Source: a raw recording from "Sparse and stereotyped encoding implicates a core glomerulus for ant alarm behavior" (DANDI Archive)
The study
The authors image odour-evoked calcium signals in the antennal lobe, the brain's first smell centre, of living clonal raider ants (Ooceraea biroi). They ask how alarm pheromones are represented across its glomeruli and how alike this is between individuals.

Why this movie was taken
It is one of many recordings in the unilateral alarm pheromone set, in which ants received alarm pheromones, with paraffin oil as negative control; it was not chosen for what it shows and may be uneventful. A transgenic worker, 97-104 days into adulthood, expresses GCaMP6s in olfactory sensory neurons, whose axons end in the glomeruli; brightness rises with calcium. The alarm pheromone 4-methyl-3-heptanone (3%) is given from 2.3 to 7.3 s. Two-photon imaging of the right antennal lobe, nominally lateral up and anterior right, though the picture may be rotated or mirrored. 40 volumes about 1.2 s apart, 0 to 47.18 s; 0.385 µm per pixel. Left: fluorescence, dim planes brightened. Right: largest dF/F among planes against the first two volumes, black 0% or less, white +150%; falls are not shown. Both project 8 of 33 planes (35-140 µm deep), so depth is lost. Sideways shifts were corrected, but movement or depth drift can still cause speckle, patches or bright edges; no bleaching correction is stated.

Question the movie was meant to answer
Does fluorescence in the antennal lobe change around the odour pulse, and if so where, when and for how long?

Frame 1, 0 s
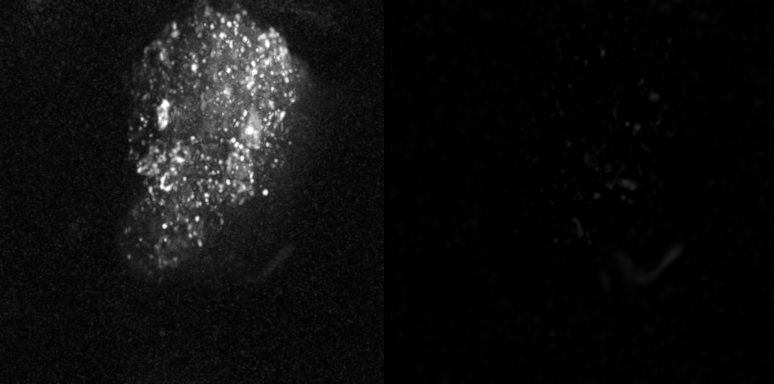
The right antennal lobe of a living ant is at rest here, before any odour. Olfactory sensory neurons in the antenna send axons into this lobe, where, as known from other work on insects, axons carrying the same receptor generally converge on one glomerulus, a ball of synapses. Clonal raider ants have about 500 glomeruli, of which only a few respond to 4-methyl-3-heptanone (PMC11265976). When an odorant opens receptor channels, spikes reach the axon terminals, voltage-gated calcium channels open, and GCaMP6s brightens. The signal therefore reports sensory input at the terminals, which local neurons may already have turned down: in flies they inhibit sensory terminals presynaptically (PMC4994068).

Resting GCaMP6s fills the lobe as a lobulated mass, showing the labelled axons and terminals. The many intense puncta could be axonal swellings or clumped indicator in this older worker; they need not mean high activity. Individual glomeruli are hard to outline because planes overlap.

The dF/F map is nearly black, with faint flecks and a weak streak outside the main neuropil. This volume is half of the baseline, so near-zero change is expected and the flecks understate later noise. From 2.3 s, 4-methyl-3-heptanone will test which glomeruli receive alarm pheromone input; a convincing response should fill a compact, glomerulus-sized territory in time with the pulse.

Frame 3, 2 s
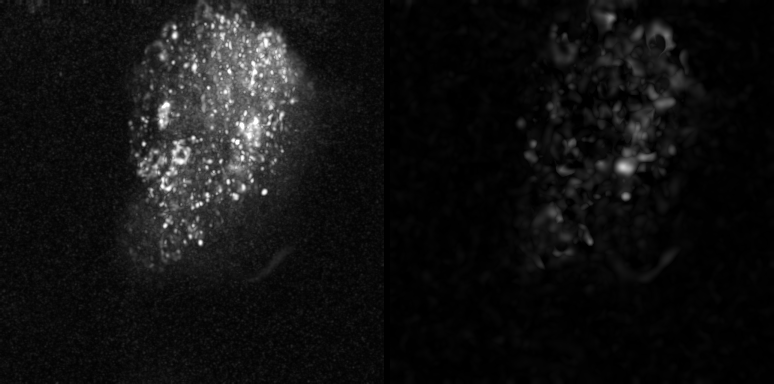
The antennal lobe has probably shifted slightly in depth just as the odour arrives, and it is too early to separate that from a sensory response. At about 1.2 s per volume, this third volume falls at roughly 2.4 s, right around valve opening. In the resting GCaMP6s image, the puncta rearrange and ring-shaped profiles appear along the lobe's edge and in its lower cluster, as if slightly different tissue now lies in each plane. The dF/F map shows matching speckle and rings across the whole lobe, which a few odour-tuned glomeruli would not produce. This is also the first volume outside the baseline, so some rise in noise is expected.

One compact patch in the middle of the lobe is clearly stronger than the rest. It could be calcium entering the axon terminals of one glomerulus, or a bright structure moving into a sampled plane. If it is pheromone input, it should keep its place and strengthen during the pulse.

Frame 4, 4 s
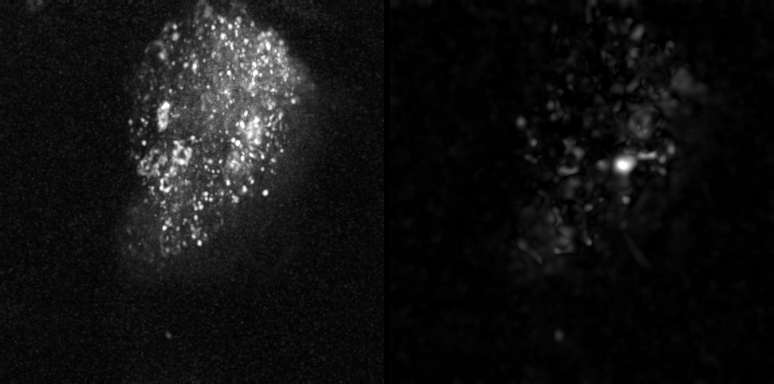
Sensory neurons feeding one spot in the middle of the lobe are now probably responding to 4-methyl-3-heptanone. The patch flagged earlier has kept its place and brightened until its core reaches the map's +150% ceiling, one volume later and about 1.3 s into the pulse. It is compact, roughly 6-7 µm across, which could fit a small glomerulus or part of one. Spikes arriving from the antenna would open calcium channels in its terminals, and calcium would build up while the odour persists. This makes input more likely than tissue shift, though a bright structure drifting further into a plane is not excluded.

Most surrounding speckle has rearranged without growing, and the ring at the lobe's upper edge has gone, as expected of motion. A short bar beside the patch persists and is now the second strongest signal in the lobe, averaging about +55%, so it may share the input. A faint rounded territory above it and a diffuse area at the lobe's edge are also visible; these could be weaker inputs, but remain close to the background. So far any clear response is sparse. A fall after 7.3 s would strengthen the case.

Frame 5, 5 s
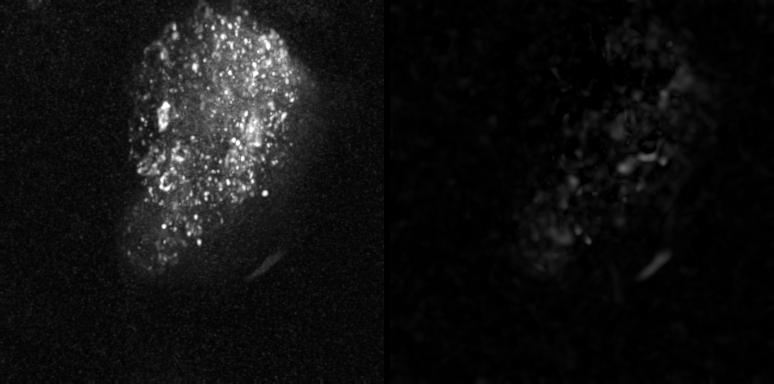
The alarm pheromone is still flowing, yet the mid-lobe patch has fallen from the map's ceiling to about a quarter to a third of it within one volume. Sensory terminals can adapt or fire only at odour onset, but GCaMP6s is slow to release calcium, and so large a fall in 1.2 s would need firing to stop abruptly. The speckle across the lobe faded in the same step, which better fits tissue moving back toward its baseline depth and carrying a bright structure partly out of plane. Some of the flash at 4 s was therefore probably motion.

What remains is the cleaner evidence. The puncta now match the pre-odour volumes better than at any time since the valve opened, yet the patch and its adjoining bar both stay raised by about 35-40%, well above the rest of the lobe. The bar's own fluorescence is also clearly higher than before the odour. That is compatible with modest calcium entry during the pulse. Alignment is not perfect: a spindle-shaped structure outside the neuropil now shows in the fluorescence image itself, so depth could still contribute. The faint diffuse areas at the upper and lower edges stay open as weak input.

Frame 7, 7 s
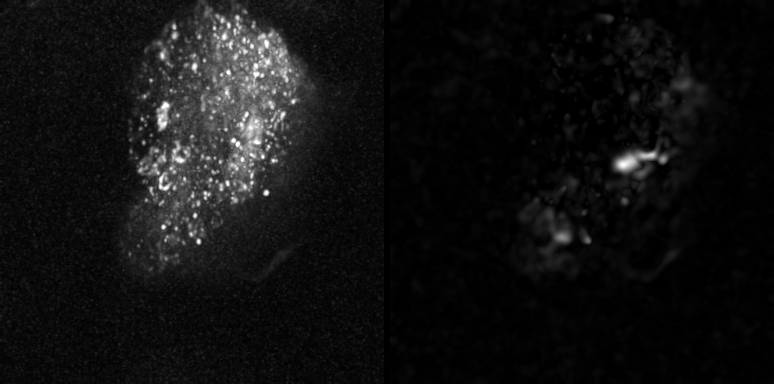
Sensory axons ending at the mid-lobe spot now look genuinely driven by 4-methyl-3-heptanone. Their dF/F has climbed over two successive volumes, and the core is back at the map's ceiling by about 7.3 s, as the pulse ends. Meanwhile the speckle in the upper and middle lobe weakened and the puncta mostly held their places, so a depth shift alone is unlikely. The steady rise fits repeated spiking loading the terminals with calcium while odour persists.

The adjoining bar has climbed in step, from about +38% at 5 s to +82%, and now joins the patch. Its fluorescence rises in the image itself too, to nearly twice its resting display brightness. It could be an incoming axon bundle or a neighbouring glomerulus sharing the input. A second, weaker patch has strengthened over the same volumes in the lower lobe and may be another input, though small bright profiles beside it still come and go. Most of the lobe stays dark, so any response is sparse. Slow decay after valve closure would support it.

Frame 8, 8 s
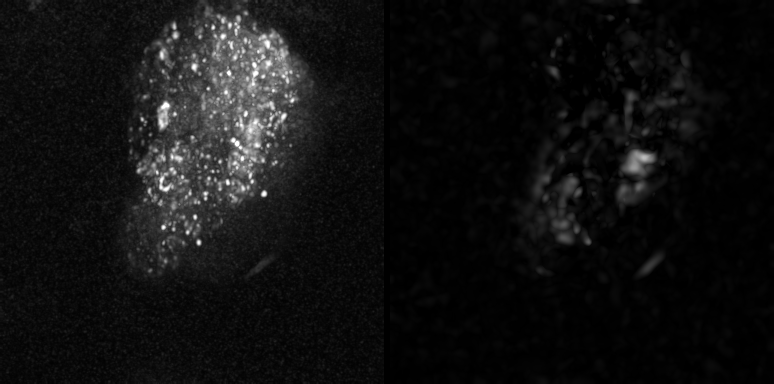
Calcium is still raised in the mid-lobe axon terminals about 1.2 s after the valve closed, but the lobe has shifted again, so the patch's own fall is not a clean decay. The patch has lost its peak and merged with the adjoining bar into a blocky territory roughly 10 µm across. Calcium decay alone would not redraw the outline, and the spindle outside the neuropil has brightened along with streaks across the lobe, pointing to a change in depth. The bar, by contrast, holds at about +80%, almost unchanged since the pulse ended. Slow GCaMP6s decay, lingering odour or continued firing could hold it there.

Just below the patch, a weaker rounded territory has appeared. It could be a neighbouring glomerulus responding late, or another part of the same one moving into a sampled plane. The lower-lobe signal has broken up and spread rather than strengthening in place, so my reading of it as a second input is weaker. The mid-lobe response remains the best candidate, with the bar giving the steadier measure of its time course.

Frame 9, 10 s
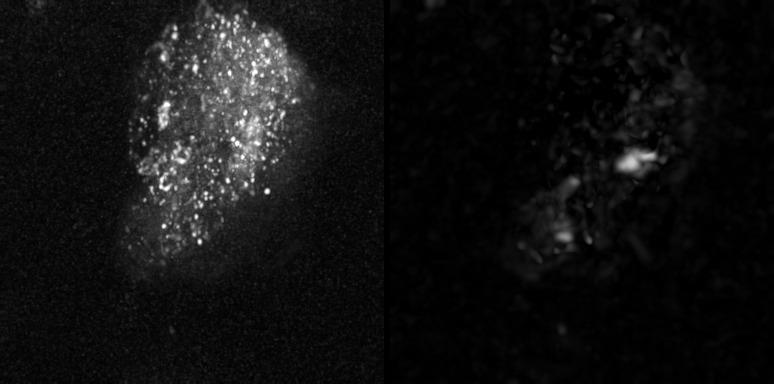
Calcium appears to stay high in the mid-lobe sensory terminals more than 2 s after the valve closed. The patch and its adjoining bar keep their places and have brightened again, while the spindle outside the neuropil and the rounded territory just below the patch have faded. Signal that persists as the tissue shifts around it fits real input better than motion alone. Its renewed rise does not fit simple decay, so part of the dip at 8 s was probably a change in depth. Odour lingering in the air or on the antenna, or receptor neurons firing beyond the pulse, could sustain it along with slow GCaMP6s decay. A lasting depth offset could also do so.

The territory below the patch was therefore probably motion, not a late-responding glomerulus. In the lower lobe, one compact spot has held its position and strengthened while its neighbours rearranged, so a second input deserves more weight than I gave it at 8 s. It still needs to persist.

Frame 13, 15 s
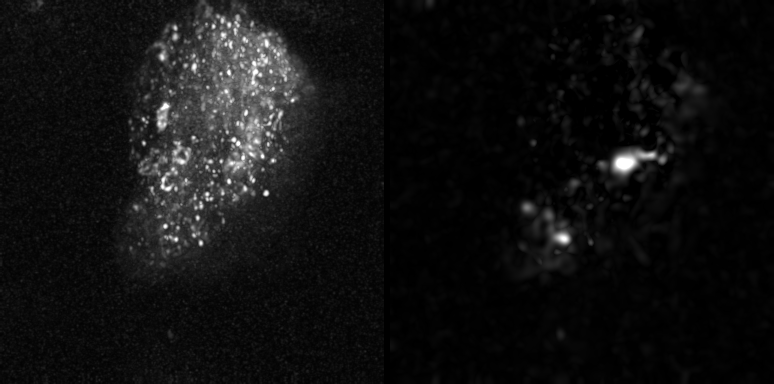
Sensory terminals at the mid-lobe spot have not settled back to rest more than 7 s after the valve closed, though tissue movement distorts the patch's own trace. The patch hits the map's ceiling near 11 s, drops by 12 s, then climbs to the ceiling again by 15 s. It alternates between a compact core with a thin bar and the blocky outline seen at 8 s. GCaMP6s does not redraw its territory that way, so the lobe is probably moving between depths, perhaps with muscle or haemolymph pumping, on top of a lasting elevation.

The bar shows that elevation more plainly. It peaks at about +92% near 11 s and stays between +76% and +83% through the patch's swings, a plateau with only a slight sag. Lingering odour or continued firing could sustain it; in flies, strong odour pulses can keep sensory neurons active after the pulse ends (PMC4994068). A lasting depth offset is not excluded.

The lower-lobe spot has now persisted in every volume, reaching the ceiling at 15 s, but it rises and falls with the mid-lobe patch. Shared motion would do that; so would shared firing. A third spot, about 20 µm from it, strengthens over the last volumes.

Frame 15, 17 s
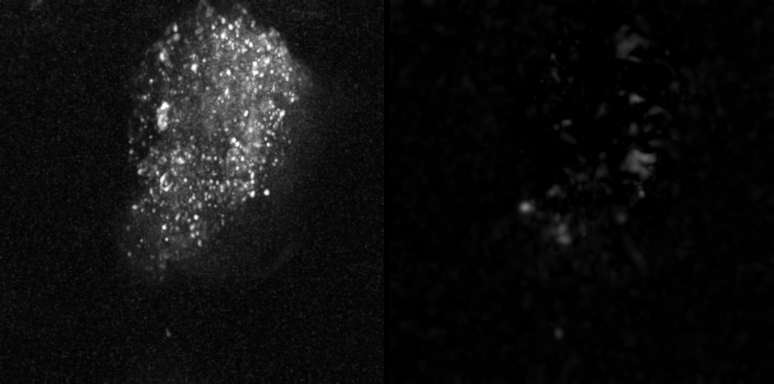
Calcium in the mid-lobe sensory terminals may be starting to fall, but tissue movement accounts for much of the drop. The patch loses its saturated core by about 16 s while its bar, its outline and most of the lobe's puncta stay in place, so reduced firing and calcium clearance could explain that first step. By 17 s it is a dim, blocky territory, just as the ring profiles in the lower lobe blur and the surrounding speckle is redrawn. That second step looks like a depth change, and the territory's weak remaining signal cannot measure how much calcium is left.

The lower-lobe spot fades alongside it, so shared motion and shared firing remain hard to separate. The third spot behaves differently: it brightens slightly by 16 s and stays compact through the shift. It may be a separate input with a later, slower time course, but it emerged well after the pulse, so a structure drifting into a plane is at least as likely.

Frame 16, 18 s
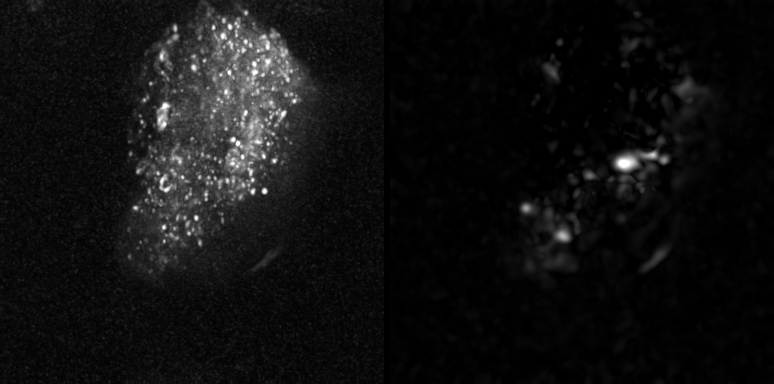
The lobe has shifted depth again, and the mid-lobe core is back at the map's ceiling about 11 s after the valve closed, so the collapse at 17 s was mainly movement. Renewed spiking could load GCaMP6s within one volume, but the blocky territory has also become a compact core with a thin bar. The spindle outside the neuropil reappears in both the fluorescence and the map, and nearby speckle is redrawn, so tissue movement is the simpler explanation.

The recovery is incomplete, however. The bar returns to about +60%, against +75 to +80% at 15 and 16 s, and the lower-lobe spot to about two thirds of its 15 s level. A slow fall in calcium may therefore have begun beneath the swings, while the saturated core can hide it.

The spindle does not track the patch reliably: it was visible at 5 s when the patch was dim and now when it is saturated. Depth alone may not set the patch's brightness, though movement need not be uniform across the tissue.

The third spot barely changes. That steadiness sets it apart, but its late onset still leaves it a weak candidate for pheromone input.

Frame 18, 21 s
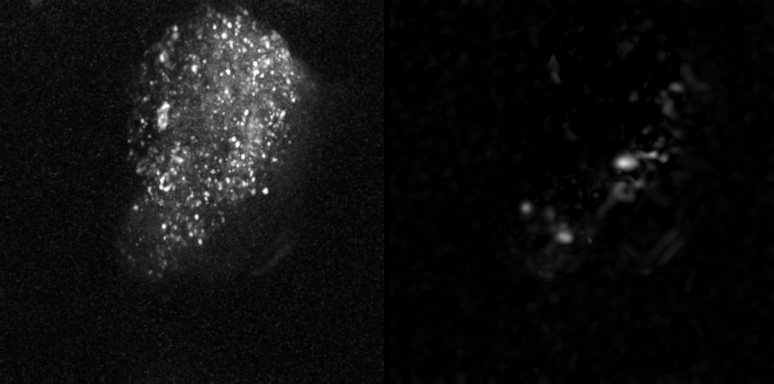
The lobe is still moving between depths, but calcium in the mid-lobe terminals now appears to be clearing beneath the swings. Near 19 s the patch drops to a dim, blocky territory and the lower-lobe spot to about half. By 21 s both are compact and bright again, about 13 s after the valve closed. Without a new pulse, two inputs falling and recovering together this fast is better explained by shared motion than by spiking.

The adjoining bar does not share the rebound: it falls steadily, from about +59% at 18 s to +49% and then +38%. The patch agrees when only its compact form is compared, falling short of the ceiling it reached at 18 s. A decline this slow, well after the valve closed, would fit odour or firing that tailed off gradually, since GCaMP6s alone would clear sooner.

The third spot stays compact throughout, dimming only slightly. A hooked, tailed territory appears below the patch as the speckle and spindle fade. It could be an axon bundle or glomerular border entering a plane, so I would not count it as a late response.

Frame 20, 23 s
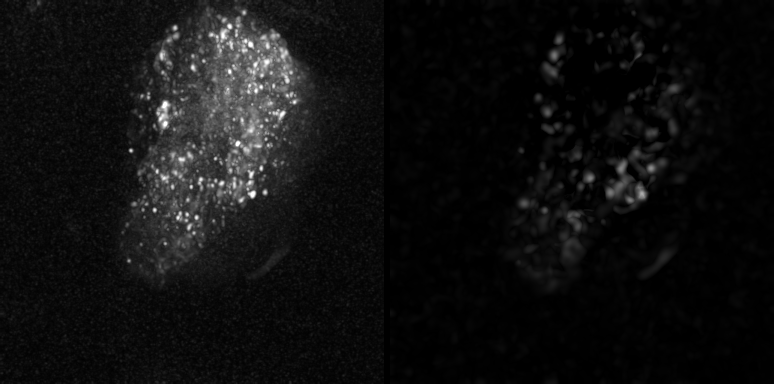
The lobe makes one of its larger depth shifts here, so calcium in the mid-lobe terminals cannot be read by 23 s, nearly 16 s after the valve closed. The preceding volume is more useful: the patch keeps its compact form and bar but is dimmer again, continuing the fall from the ceiling at 18 s through 21 s. Slow calcium clearance would produce that trend. However, new speckle beside the patch and a brighter spindle outside the neuropil suggest the tissue was already moving, so the support is modest.

By 23 s the puncta are rearranged, and speckle covers most of the lobe. The patch has given way to a fragmented territory just below it, near the earlier hooked one, and the lower-lobe spot to ring-like pieces. Sensory input would not redraw so many outlines at once, so I would not read this as a new response. The third spot also weakens, making it less independent of movement than I suggested.

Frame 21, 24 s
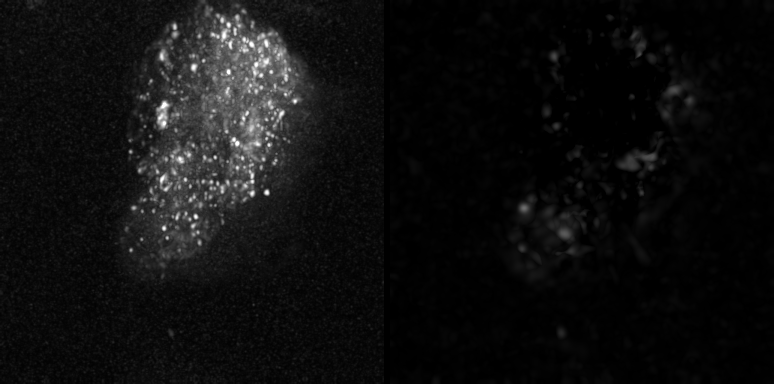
The lobe has moved part of the way back from its 23 s excursion, so the mid-lobe sensory terminals are visible again, with only weak dF/F nearly 17 s after the valve closed. Speckle clears from most of the lobe within one volume, and the fragmented territory below the patch largely disappears. This supports reading those fragments as displaced tissue.

The patch returns in the dim, blocky form seen at 17 and 19 s, joined to its bar, at very roughly a quarter to a third of the map's ceiling. Lower calcium could contribute, but this form was already dim earlier, so it cannot extend the decline seen in the compact form.

Two compact spots return in the lower lobe as the ring-like pieces go, again in step with the movement. The upper lobe's dark interior is at or below baseline, so it shows no widespread late activation but could hide a fall. A small structure appearing well outside the neuropil is not glomerular input.

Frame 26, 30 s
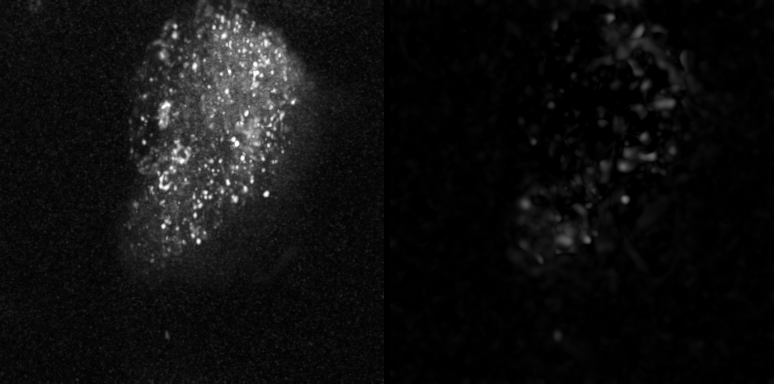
The lobe passes through its quietest stretch since the pulse, when calcium in the mid-lobe sensory terminals looks close to rest, before movement obscures it again. By about 25 s most speckle has faded, suggesting tissue near its baseline position, yet the patch and bar are weak. By 27 s, some 19 s after valve closure, the patch is at baseline and the bar is only about +17%. The comparison with the pulse is telling. At 5 s, with the tissue about equally well aligned and a spindle likewise visible outside the neuropil, the patch and bar were at +35-40%. Depth therefore does not easily account for the difference, and calcium has probably largely cleared.

The patch partly returns at 28 s, nearly vanishes at 29 s and reappears in pieces at 30 s, never nearing its earlier ceiling. Swings without odour, amid rising speckle, point to motion, as does the small structure far from the lobe, which leaves as the spindle appears and returns as it fades. The sharp new spot below the patch at 30 s is probably a displaced punctum.

The third lower-lobe spot persists throughout, dimming only late, so it is steadier than I allowed at 23 s, but its late onset still argues against pheromone input.

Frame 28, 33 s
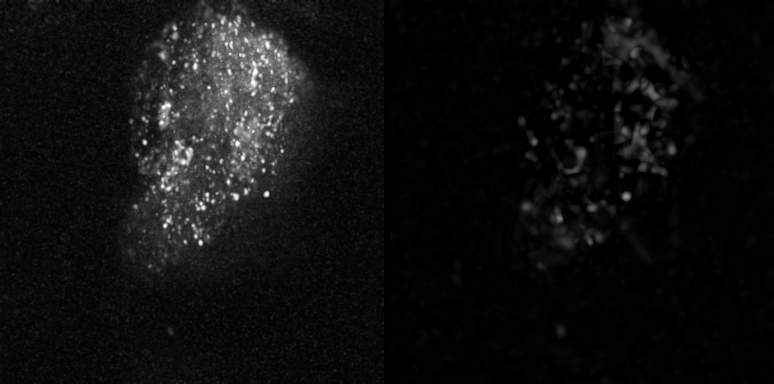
The antennal lobe is still moving, and the mid-lobe sensory terminals regain a strong apparent calcium signal at about 31 s, some 24 s after valve closure, then lose it within one volume. The patch returns with its compact core and thin bar, its core well above the 30 s level. Spontaneous spiking could load GCaMP6s this quickly, but a compact lower-lobe spot brightens alongside it and the band along the lobe's upper edge spreads, favouring shared movement.

By 33 s a branching set of fragments lies just above the patch's place, and a hook curves around a cluster of puncta across the lobe. Such outlines suggest displaced tissue, not newly active glomeruli. The sharp spot below the patch persists almost unchanged, fitting a displaced punctum.

The rebound shows that depth alone can light the core, so part of the signal at 4 s was probably position as well. It does not undo the fall, though: the core at 31 s averages about 60% of its level at 4 and 15 s, when the puncta were in much the same arrangement, and the bar is also weaker than at 15 s. The lobe has now settled further from its baseline position, so later values compare poorly with the pulse.

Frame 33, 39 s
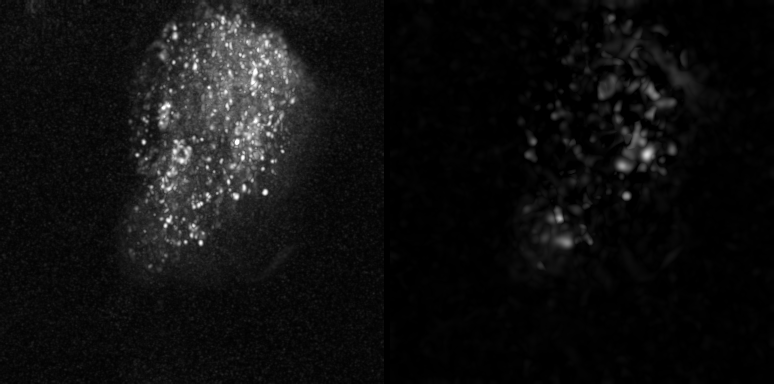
The lobe is still moving, and the mid-lobe sensory terminals again show strong apparent calcium, now up to 32 s after valve closure with no new odour. The core and thin bar reappear near 35 s, vanish by 36 s, and the core returns by 39 s. Meanwhile a second spot, roughly 10 µm away where the bar lay, emerges at 38 s and becomes the brighter of the two. They could be neighbouring inputs firing spontaneously, but two structures entering the sampled planes at different depths fits the shifting spindle outside the neuropil better. The earlier "patch and bar" may therefore be two structures rather than one responding glomerulus.

The lower-lobe signal brightens again whenever the core does, still favouring shared movement. A rounded, glomerulus-sized profile appears in the upper lobe at 38 s and persists, but far too late to be a convincing pheromone response. The branching fragments and sharp spot also stay, and the puncta now lie further from their baseline arrangement than at any time during the pulse. These rebounds therefore cannot be set beside the pulse-time rise as if the tissue were in the same place.

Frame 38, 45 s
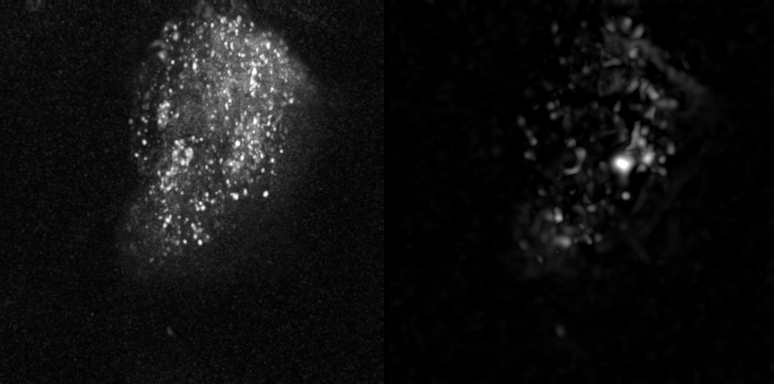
The lobe is see-sawing between depths, and this best explains why the mid-lobe sensory terminals reach the map's ceiling again at 45 s, nearly 38 s after the valve closed. The core and its neighbouring spot trade places. The core gains through 41 s, dims at 42 s as the neighbour peaks, then returns and saturates while the neighbour drops below its peak without disappearing. Alternating spikes could do this in two inputs, but the spindle outside the neuropil appears at 42 s with the neighbour, while a hook across the lobe and a small structure far outside it accompany the brighter core. This supports two structures at different depths, though the spindle accompanied a saturated core at 18 s, so the pairing is not fixed.

The lower-lobe signal does not rise with the core at 45 s, so their link is looser than I said at 39 s. Speckle, the upper-lobe profile and the sharp spot persist, and the puncta are now about as far from their baseline arrangement as they get, which points to a lasting offset. Spontaneous firing may add to the last surge, but signals at this displaced depth neither support nor rule out a response during the pulse.

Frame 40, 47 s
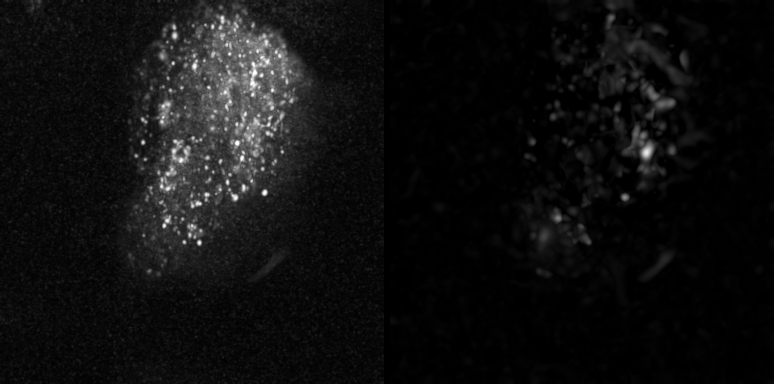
The lobe makes one more depth swing as the recording ends, and the mid-lobe core's last surge collapses too fast to be simple calcium clearance. It falls from the map's ceiling to a faint remnant by about 46 s and is gone by 47 s, whereas GCaMP6s would be expected to keep terminals bright for longer after spiking stopped. Most nearby puncta and the small structure far outside the lobe hold their places at 46 s, so the core probably occupies a thin depth range and slips out of plane with a small shift. By 47 s that outer structure has vanished, the spindle has appeared, and the neighbouring spot stays bright, supporting two structures at different depths.

The sharp spot, lower-lobe spots and speckle remain, so the tissue has not returned to baseline alignment. The late rebounds belong to this displaced state. Nearer baseline alignment, the mid-lobe signal rose during the pulse, stayed up for several seconds and had mostly gone by 27 s. I read that as a probable, sparse sensory response to 4-methyl-3-heptanone, its size distorted by motion.

